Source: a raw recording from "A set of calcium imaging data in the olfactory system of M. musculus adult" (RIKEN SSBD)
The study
In vivo two-photon GCaMP imaging of sensory neuron cell bodies, their axon terminals in olfactory bulb glomeruli, and mitral/tufted cells, comparing activity during nasal airflow and during odors at several dilutions.

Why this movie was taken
It is one recording of many, from the increased-airflow series; it was not chosen for what it shows and may be uneventful. It films olfactory bulb glomeruli in a living adult mouse; that the signal is from mitral/tufted cell dendrites is inferred. GCaMP (variant not recorded) brightens when calcium rises. Artificial sniffing is one cycle per 0.6 s (inferred). Airflow rates and stimulus times are not recorded; an onset near 43 s is inferred from other trials in the series. Both panels show the same 485 x 24 µm strip (0.66 µm per pixel, enlarged 3x). Top: fluorescence, gray, fixed contrast, lightly smoothed. Bottom: dF/F against the 36-41 s mean, blurred 4 µm: black no change, red +30%, yellow +80%, white +150% or more, blue -25%, cyan -50%. 267 frames, 0.105 s apart, each the mean of 3 scans, cover 36.0-63.9 s of a 70 s recording. No motion or bleaching correction; detector offset not subtracted.

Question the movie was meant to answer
Does the calcium signal in this strip change when nasal airflow is increased, and if so when, where and in which direction?

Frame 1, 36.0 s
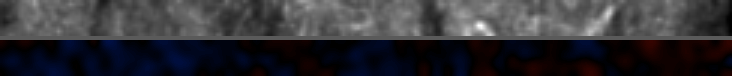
Each olfactory bulb glomerulus is a ball of neuropil where axons of sensory neurons sharing one odorant receptor excite the dendritic tufts of mitral and tufted cells, while local periglomerular and short-axon cells shape that input through inhibition. The GCaMP signal here is probably in the mitral/tufted dendrites, so it would report calcium entering as they depolarise and spike. Other work shows that many mouse sensory neurons respond to air pressure as well as odorants, so airflow alone can drive glomeruli in time with sniffing. Increasing the flow tests whether that mechanical drive excites these dendrites, suppresses them through local inhibition, or does both in different glomeruli.

At 36.0 s the dendrites appear to be in their resting state. Broad stretches of moderately fluorescent neuropil, probably parts of several glomeruli, are separated by darker gaps that may be interglomerular borders or blood vessels. A compact bright spot and a slanted bright process could be a cell body and a thick dendrite. Calcium lies close to the baseline mean, slightly below it across much of one half and slightly above it in patches toward the other end. This frame belongs to the baseline period, so such weak differences could be sniff-linked fluctuation, slight movement or noise, and no glomerulus is clearly activated.

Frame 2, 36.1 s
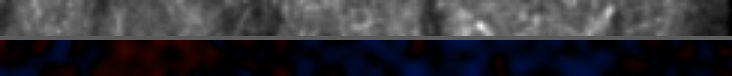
The dendrites remain at rest, with no airflow response, and the weak pattern of the previous frame has partly reversed. One stretch of neuropil about 80 µm long, lying between two darker gaps and so possibly a single glomerulus, moves from about 3% below its baseline mean to about 3% above it. Much of the neuropil around the bright spot and slanted process slips about 3% below. The earlier differences between the two halves therefore do not mark lasting differences in glomerular activity.

The rise could be a small sniff-locked calcium entry, since sensory axons can excite all the tufts of one glomerulus together, but that would need to recur with the 0.6 s cycle. The dip could be the matching trough of a rhythm with different timing, as resting dendrites that keep some tonic calcium can lose a few percent of it between sniffs. Both changes are larger than the scatter expected for areas this wide, so detector noise is a poor explanation, but a slight change of focus cannot be excluded from two frames.

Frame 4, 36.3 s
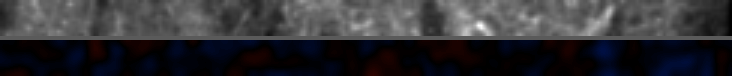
The dendrites are still at rest. The roughly 80 µm stretch of neuropil that had risen slightly stays up for about 0.2 s, then falls by 3-4%, back to its baseline mean, within a single 0.1 s step. Its spread and brief persistence make pure detector noise less likely, and shared sensory input to one glomerulus could produce a small rise like this. GCaMP releases calcium over a hundred milliseconds or more, but a fall of a few percent in that time is small enough to be the decay of such a signal. A sniff-locked input should lift the same stretch again near 36.7 s, whereas a chance change of focus need not.

The dips around the bright spot and slanted process have also mostly gone, leaving small scattered differences of both signs. This brief loss argues against sustained inhibition there. The bright spot looks like the top of an arch around a darker centre, as expected if GCaMP fills a cell body's cytoplasm but not its nucleus, though curving dendrites could look the same.

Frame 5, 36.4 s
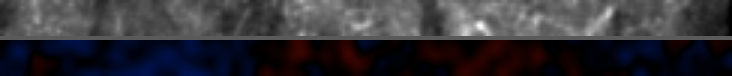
The dendrites still show only weak resting fluctuation, with no airflow response. The roughly 80 µm stretch, possibly one glomerulus, goes from its baseline mean to 4-5% below it, while patches of neuropil near the bright spot move about 2% above. A rise near 36.1 s and a dip now, about half a 0.6 s cycle later, would fit sniff-locked input, with calcium cleared between sniffs. One swing cannot establish a rhythm, so a return of the rise near 36.7 s remains the test.

The dip also spreads across the darker gaps into neighbouring neuropil, but there it is only about 2% deep, little more than that tissue's ordinary scatter. The single-glomerulus reading therefore stands, since the change is strongest inside the stretch. The opposite changes in the two regions cannot come from one sideways shift of the whole tissue, which stays in place. Local inhibition could lower calcium in one glomerulus while another rises, as could a difference in sniff timing, but changes this weak and brief do not separate the two.

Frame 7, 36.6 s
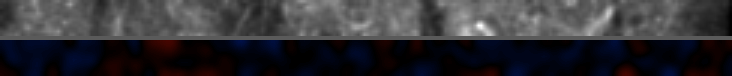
The dendrites remain at rest with no airflow response, but the roughly 80 µm stretch passes the first part of its test. After staying slightly below its baseline mean through 36.5 s, its neuropil rises slightly above it in patches, about 0.5 s after the first rise and close to the 0.6 s sniff cycle. The rise lies mostly between the two darker gaps while neuropil on either side stays slightly low, which partly restores the single-glomerulus reading. Sensory axons converging there could be giving the tufts a small excitation with each sniff.

Neuropil around the bright spot meanwhile slips from slightly above its mean to slightly below. Opposite phases could reflect different sniff timing or local inhibition between glomeruli, but that is a guess. Breathing movement could recur at a similar interval, and one repeat of so weak a change does not prove a rhythm. Another rise near 37.2–37.3 s would strengthen the case.

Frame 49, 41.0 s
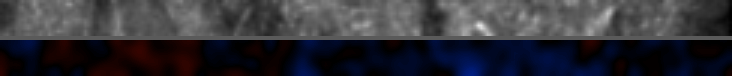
The dendrites have kept their resting state for more than four seconds, with no sustained rise or fall and no airflow response, as expected before the inferred onset near 43 s. What has strengthened is the rhythm: neuropil of the roughly 80 µm stretch rises and falls by about 3-4% around its mean every 0.60 s through the whole interval. It is above baseline at 40.4 s, below it at 40.6-40.7 s and above it again at 40.9-41.0 s, eight cycles on from the 36.1 s rise. Sensory axons converging on one glomerulus could give its tufts a small excitation with each sniff; in other mouse recordings glomerular input follows the sniff rhythm even without odor (PMC7378796).

Neuropil around the bright spot swings by about 2-3% and half a cycle apart, and the neuropil between the two regions swings more weakly at an intermediate time. Neuropil beyond the other end of the first stretch shows no clear rhythm. Each region brightens and dims as a whole while its structures stay in place to within about 0.1 µm, so sideways tissue movement is a poor explanation, though small focal movement is not fully excluded. Different sniff timing or local inhibition could set the opposite phases. An airflow response would have to exceed or outlast this rhythm.

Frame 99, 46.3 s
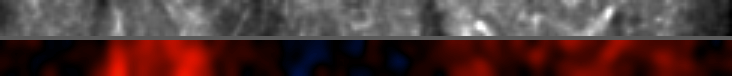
The mitral/tufted dendrites are now responding, as expected if increased airflow drives sensory axons mechanically. Excitation begins in the possible glomerulus between the two darker gaps at 43.2 s, when calcium is about 14% above baseline, and reaches about 45% at 43.45 s, with 50-60% in its brightest parts. Neuropil around the bright spot and slanted process follows at about 43.45 s and reaches 18-20% within one or two sniffs, so it joins about 0.2 s later. The neuropil between the regions also rises, to about 10% at 43.7 s, but is near baseline again by 45.5-46 s; a broad, weakly driven input or out-of-focus signal could give such a transient.

The response is already weakening. Calcium in the first glomerulus peaks at 45%, 42% and 37% in the first three sniffs, but at about 28% at 45.9 s, and falls to 12-13% at 46.1-46.2 s. Even that trough exceeds the resting rhythm, so each sniff probably adds calcium before the previous load has cleared. Neuropil around the bright spot is strongest, at about 15-16%, when the first glomerulus is weakest. Its delayed onset favours later excitation over net inhibition as the source of the opposite swings. Different sizes and onset times along the strip also rule out one movement of the whole tissue.

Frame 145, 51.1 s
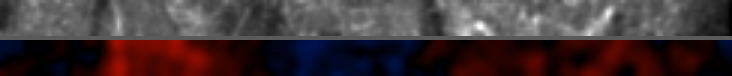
The mitral/tufted dendrites are still responding almost five seconds later, but excitation has weakened to a plateau and a small decrease has appeared beside it. In the possible glomerulus between the two darker gaps, sniff peaks fall from 23-27% at about 47.0-47.6 s to mostly 16-21% from 48.2 s on. Calcium now swings from about 5% above baseline at 50.9 s to about 16% at 50.6-50.7 s. Sensory adaptation or inhibition of axon terminals could cause the weakening; after prolonged odor, a comparable loss was traced mainly to the sensory neurons (PMC4585128). Neuropil around the bright spot and slanted process stays raised by roughly 4-10% and still peaks later, at 50.9-51.0 s, so the timing difference persists.

The neuropil between these regions has slid gradually from near baseline to about 2-3% below it through the whole cycle, with about 5% in its most affected patch. Neuropil beyond the first glomerulus only fluctuates, a few percent up near 49.6 s and a few percent down near 50.7 s. Inhibition recruited by the active glomeruli, through periglomerular or short-axon cells, would fit the slow slide. Uncorrected bleaching or slow focal drift could also produce so small a decrease; recovery after the airflow falls would favour inhibition.

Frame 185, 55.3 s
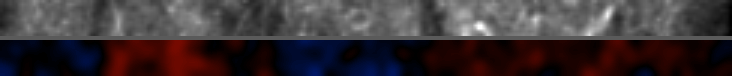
The mitral/tufted dendrites are still following each sniff, and for most of this interval the response has held steady. In the possible glomerulus between the two darker gaps, calcium peaks at 16-18% above baseline with each sniff until about 54.3 s and falls to about 4-7% between sniffs until about 53.5 s. In the last sniffs it slips a little, with a peak of about 14% at 54.8-54.9 s and troughs of 2-4%. The swing is therefore almost unchanged, at about 11-12%. Neuropil around the bright spot and slanted process now falls almost to baseline between peaks of about 8-9%. It still peaks roughly 0.3 s later, so the timing difference has lasted through the response.

The neuropil between these regions deepens slowly from about 2-3% to about 4% below baseline. A shared downward drift of this size could account for much of the late slip in the first glomerulus, so that slip is not firm evidence of further loss of carried-over calcium. Sensory adaptation, presynaptic inhibition or reduced airflow could add to it, since the end time of the flow is unrecorded. The decrease grows while the excitation stays level, which fits a slow process such as bleaching, focal drift or lingering inhibition better than inhibition that simply tracks these glomeruli.

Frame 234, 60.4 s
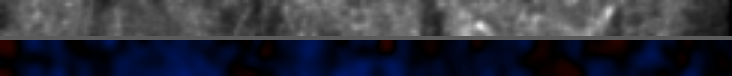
The mitral/tufted dendrites have lost the excitation, and the two regions lose it at different times. In the possible glomerulus between the two darker gaps, the last raised sniff peak is about 11% at 55.4 s, and calcium is at baseline by 55.7 s. Neuropil around the bright spot still gives a peak of about 6% at 56.2-56.35 s and reaches baseline near 57 s, with the slanted process slightly later still. A return to ordinary airflow would remove the extra mechanical drive; the longer tail could reflect a longer-lasting response in those dendrites.

By 56.4 s the first glomerulus swings around a level about 4% below the original baseline. At 59.9 s it is about 8% below and at 60.1-60.2 s about 1% below, a swing like that at rest. One sniff peak, at 57.8-57.9 s, reaches about 4% above baseline. Neuropil around the bright spot is lowest at 60.1-60.2 s and near baseline at 60.4 s, so the opposite timing also survives.

The neuropil between these regions continues down to about 6% below baseline at 59 s and stays near 5% at 60.4 s. It has not recovered, failing the recovery test for inhibition recruited by the active glomeruli. Most of the strip has now settled a few percent low, so bleaching or focal drift is plausible, although lingering inhibition or an after-response undershoot could contribute.

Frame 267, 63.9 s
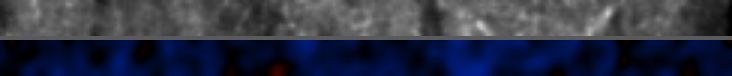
The mitral/tufted dendrites show no renewed excitation and keep only a weak sniff-linked rhythm, on a level a few percent below the original baseline. In the possible glomerulus between the two darker gaps, most sniff peaks since 60.4 s return close to baseline, and one reaches 3% above it at 61.4 s. The last two peaks, near 63.1 and 63.7 s, stay about 4% below, with a trough of about 9% at 63.5 s between them. Neuropil around the bright spot is least reduced at 63.5-63.6 s, at about 4% below, and lowest at 63.8-63.9 s, at about 7%, so the opposite timing also persists.

The neuropil between these regions has stopped falling and stays about 5% low without clear recovery. The neuropil around the bright spot averages about 4% low for most of the interval and slips further only in the last second. Steady bleaching does not fit well, because the middle neuropil fell only weakly before the response, faster during and after it, and then levelled off. A slow focal shift, a vascular change or lingering inhibition could each do this, and the movie cannot choose between them. Averaged over several cycles, the bright spot keeps its shape, so its flicker between frames is not evidence of movement. The firm result remains a selective, weakening, sniff-linked increase in calcium; airflow-driven suppression is unproven.

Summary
In an olfactory bulb glomerulus, sensory axons sharing one receptor excite mitral and tufted dendrites. Moving air alone is thought to entrain sensory neurons, partly because they are mechanosensitive (PMC7378796), so stronger airflow can act as a stimulus. From 36 to 43 s the neuropil showed a weak but regular rhythm at 0.60 s: about 3-4% either side of the mean in the possible glomerulus between the two darker gaps, and 2-3%, half a cycle apart, around the bright spot. At 43.2 s calcium rose in the first region, reaching about 45% at 43.45 s and 50-60% in its brightest parts. Neuropil around the bright spot followed about 0.2 s later and reached about 20%. The neuropil between rose briefly to about 10% and was near baseline again by 45.5-46 s. Excitation weakened most before about 48 s, then held a plateau with sniff peaks mostly of 16-21% and troughs of about 5%. It ended by 55.7 s in the first region and near 57 s around the bright spot.

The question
Yes for a rise, with one limit. If the inferred flow step near 43 s is right, calcium rises in at least two regions, first by about 45% and then by about 20%, and stays raised, while weakening, for about 12-14 s. Neuropil beyond the first glomerulus hardly changes, so the response is selective. The neuropil between the two regions, after its brief rise, falls slowly to about 3% below baseline at 51 s and about 6% at 59 s, and is still about 5% low at 63.9 s, so suppression is unproven. Without recorded flow times, and with one trial, the link to airflow rests on timing.

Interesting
1. In the first glomerulus, calcium left between sniffs falls from about 23% near 44 s to about 5% by 50 s, while the swing with each sniff falls only from about 20% to about 12%. The sustained part may adapt more than the signal tied to each sniff. The fading is clear; its cause is not. After prolonged odor, a loss of glomerular response was traced mainly to the sensory neurons (PMC4585128). Imaging sensory axon terminals at the same flow, with and without GABA-B block, would separate receptor adaptation from presynaptic inhibition.

2. The two responding regions keep opposite sniff timing before, during and after the response. The second region also starts about 0.2 s later and outlasts the first by about a second, so its rhythm is probably a delay and not an inversion. Different input latencies or local circuits could set it; inhalation-linked glutamate input to these dendrites is known to vary in latency and duration (PMC8059884). The rhythm is strongest in the same places as the airflow response, and the structures stay in place to within about 0.1 µm, so it is probably neural. A calcium-insensitive second label and varied sniff rates would test the remaining doubt about focus.

3. The neuropil between the regions declines mainly between 45 and 59 s and then levels off. Steady bleaching would have acted from the start and continued to the end, so it fits poorly. Slow inhibition, a vascular change and focal drift remain guesses. The first glomerulus also settles a few percent low after its response, about as low as this neighbour, so it gives no separate evidence for an after-response undershoot. Unstimulated trials with motion correction and a second label would test it.

